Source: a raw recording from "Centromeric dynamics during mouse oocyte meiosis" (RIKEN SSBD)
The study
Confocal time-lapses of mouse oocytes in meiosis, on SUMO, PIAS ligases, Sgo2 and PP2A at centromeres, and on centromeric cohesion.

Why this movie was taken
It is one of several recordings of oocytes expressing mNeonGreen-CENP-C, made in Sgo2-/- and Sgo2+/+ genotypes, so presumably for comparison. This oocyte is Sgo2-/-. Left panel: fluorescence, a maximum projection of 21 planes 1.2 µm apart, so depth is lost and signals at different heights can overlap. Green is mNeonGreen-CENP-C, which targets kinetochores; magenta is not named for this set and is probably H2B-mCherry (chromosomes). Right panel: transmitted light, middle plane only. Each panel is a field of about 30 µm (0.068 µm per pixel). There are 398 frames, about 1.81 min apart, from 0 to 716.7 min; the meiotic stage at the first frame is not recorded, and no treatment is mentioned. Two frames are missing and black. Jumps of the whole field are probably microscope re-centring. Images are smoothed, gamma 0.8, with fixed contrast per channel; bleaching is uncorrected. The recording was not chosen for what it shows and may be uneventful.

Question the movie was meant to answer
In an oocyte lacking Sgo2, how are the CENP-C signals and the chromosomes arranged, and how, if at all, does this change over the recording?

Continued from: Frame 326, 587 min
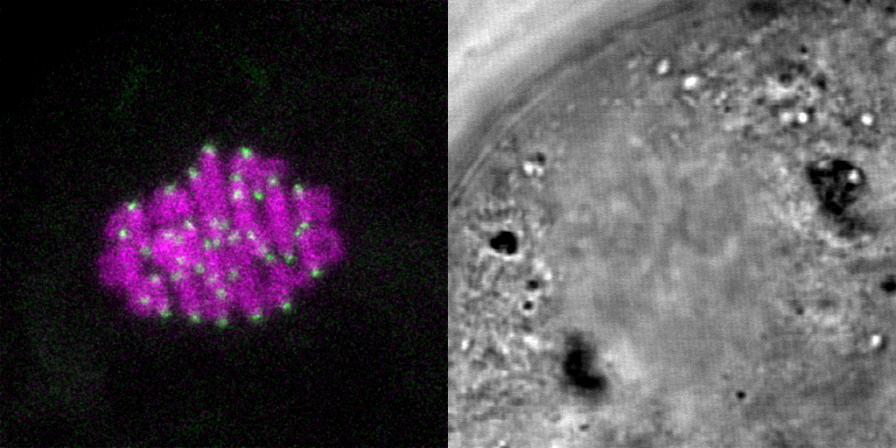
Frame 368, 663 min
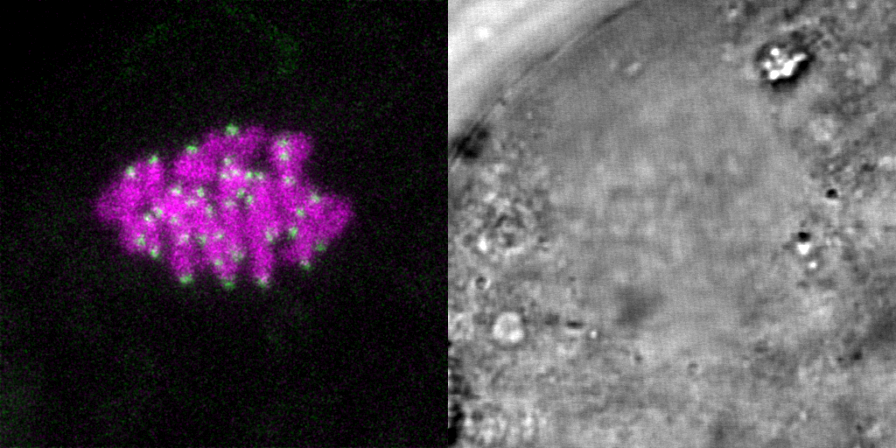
The oocyte stays in metaphase I with its homologues still joined, and the lengthening at 587 min first grows, then reverses. The arm on the cortical face keeps advancing, leads its nearest neighbour by 1 to 1.5 µm at 589-594 min, and is level again by about 601 min. Its return within ten minutes fits a bivalent pulled unevenly but still held by chiasmata. The outermost CENP-C foci on the two poleward faces reach about 12.5 µm apart with that arm, drop below 11 µm by 605-610 min, lie 11 to 12 µm apart at 616-643 min, then only about 10 to 10.5 µm apart by 654-659 min. Around 625-637 min, slender rods stand in parallel between clear gaps; by 650-663 min these close again and foci crowd mid-plate. This probably combines tilt with bivalents shifting, not progressive chiasma loss. A notch opens at one end of the plate, but no midzone forms.

The pole patch becomes a more continuous arc, still a few micrometres from the cortex, so the approach remains stalled.

In other studies, Sgo2 also limits bivalent stretching and helps silence the spindle checkpoint (PMC3816256), so eleven hours without anaphase could reflect its absence. Unknown starting stage, imaging stress and the lack of a control in this recording prevent a conclusion.

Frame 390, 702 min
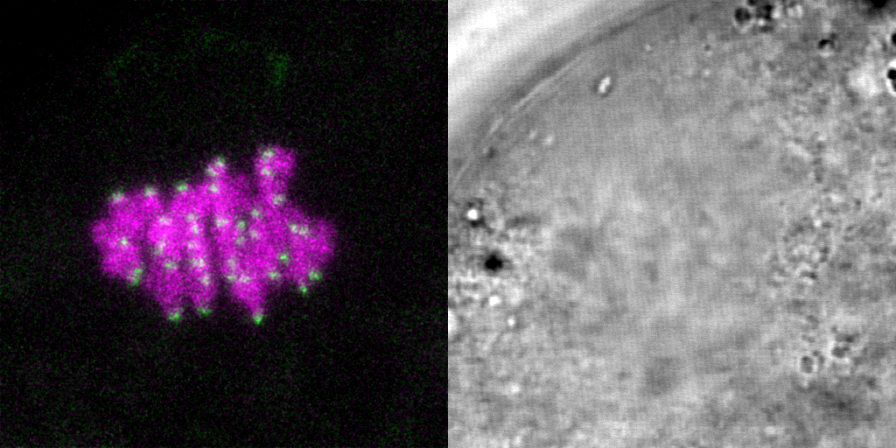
The oocyte is still in metaphase I after 702 minutes, and the compaction seen at 663 min reverses as its bivalents pull back into parallel rods. The outermost CENP-C foci on the two poleward faces go from about 10.5 to 11 µm apart by 670 min, then hold near 11 µm, so opposing pull and the resistance of chiasmata seem balanced.

From 670 to 695 min a CENP-C-tipped arm leads its neighbours by up to about 1 µm toward the pole away from the cortex, and is nearly level with them at 702 min. As the rods swing upright after 690 min, a bivalent end on the cortical side stands clear again beside the reopened notch. Chromatin still joins both arms to the mass, so fluctuating pull plus turning explains them better than homologue release.

The long gap crossing the plate runs between bivalents, along the spindle axis, and no midzone opens. Close double foci do not disperse. The probable pole, plate and cell edge shift together, so cortical approach remains stalled.

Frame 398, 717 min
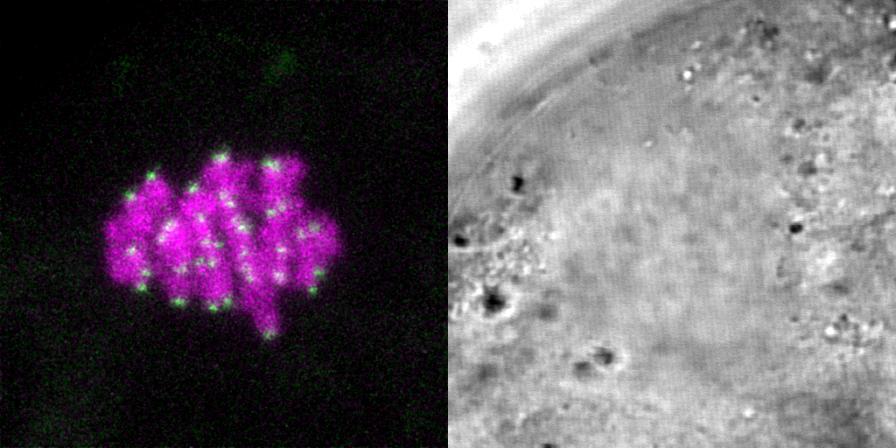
The oocyte ends the recording in metaphase I, with one chromosome arm pulled toward the pole away from the cortex. Its CENP-C-tipped end is nearly level with its neighbours until 704 min, then gains ground unevenly, mostly between 709 and 715 min, and leads by almost 2 µm at 717 min. The chromatin behind it draws into a narrow neck, suggesting a bivalent stretched by its kinetochore. The rods also slant together over this interval, so turning may contribute, but neighbouring ends do not advance with it. Earlier arms led this far and fell back; whether this one would is unknown.

No midzone opens, other bivalents stay in rows and the arm remains attached, so this is not anaphase. Its tip foci stay close, showing no obvious sister separation.

Over nearly 12 hours this Sgo2-/- oocyte turns its spindle and keeps shifting bivalents without parting homologues. Sgo2's role in protecting cohesion at anaphase I therefore cannot be judged. The persistence in metaphase cannot be put down to its loss alone either: another Sgo2-/- oocyte in this data set parts its homologues, while one Sgo2+/+ oocyte stays undivided throughout a recording of 437 min.

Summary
In meiosis I, sister kinetochores pull as one unit toward a pole, while chiasmata and arm cohesion hold homologues together against that pull until separase acts. This Sgo2-/- oocyte begins with bivalents spread along a shared axis, many carrying CENP-C at both ends. By 61 min they appear nearly end-on, most likely because the spindle or oocyte turned. By 181-190 min they form a metaphase I-like band with CENP-C foci fringing both poleward faces.

The spindle axis turns through roughly 60° between 235 and 325 min. The chromosomes' centre lies about 15 µm from the nearest cell edge at 235-251 min, appears farther away until about 350 min, and is back near 15-16 µm from 361 min on. Net migration to the cortex is therefore not shown, although one probable pole stays within a few micrometres of it. From 365 min on, bivalents loosen and tighten, and single CENP-C-tipped arms advance and fall back, which fits fluctuating kinetochore pull, with tilt contributing. The slender bivalent visible from about 377 min can be followed as it leads the cortical face, falls level at 491-505 min and leads again at 511 and 538 min; the same arm leads once more at 589-594 min. At 717 min another arm leads by almost 2 µm toward the pole away from the cortex. No chromatin-free midzone opens, so anaphase I is not seen.

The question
The movie answers this partly. Without Sgo2, bivalents persist for 717 min, with CENP-C at both ends of resolvable rods (0, 338-348 and 585 min) and along both poleward faces of the plate (325 and 464 min). They change from a spread group to a plate that turns and repacks, its outermost CENP-C foci staying about 10-12.5 µm apart, but homologues do not visibly part. About 38 foci can be counted throughout, close to the 40 sister-kinetochore pairs expected of 20 bivalents. This fits sisters staying close, although projection prevents reliable pairing.

Because anaphase is absent, the movie cannot test centromeric protection. The comparison recordings do not assign the absence to Sgo2 loss. Of two Sgo2+/+ oocytes, one enters anaphase I about 316 min into its recording and the other shows none within 437 min. Of three other Sgo2-/- oocytes, one parts its homologues at about 575 min, while two show no anaphase by 717 min. Starting stages are unknown.

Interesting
1. Single arms repeatedly lead their neighbours, and the last draws into a narrow neck at 717 min. In other work Sgo2 limits bivalent stretching (PMC3816256). However, the foremost focus leads by a median of about 1.4-1.5 µm, and the outermost foci lie about 11 µm apart, both here and in the two Sgo2+/+ oocytes. Confidence is moderate for uneven pull; these projections show no Sgo2 effect. Track bivalents in 3D in both genotypes, then depolymerise microtubules and look for recoil.

2. The oocyte stays in metaphase I for more than eight hours after the plate is evident. The spindle checkpoint may remain active: in other work 40% of Sgo2-null oocytes failed to activate the APC/C, against 12% of wild type (PMC3816256). Imaging may also have harmed the cell. The persistence is clear, its cause unknown. Image Mad2 and securin, inhibit Mps1, and compare unimaged and Sgo2+/+ oocytes timed from nuclear envelope breakdown.

3. Faint CENP-C-channel patches flank the chromosomes, and one often appears as an arc (325 and 464 min) or two separated patches (585 and 717 min). This could be a broad, ring-like acentriolar pole. Similar patches flank the chromosomes in Sgo2+/+ oocytes, so they do not depend on Sgo2 loss. Pole identity is moderately likely; CENP-C there is uncertain, because autofluorescence or free reporter could contribute. Co-image pericentrin and tubulin, with oocytes lacking the reporter as a control.

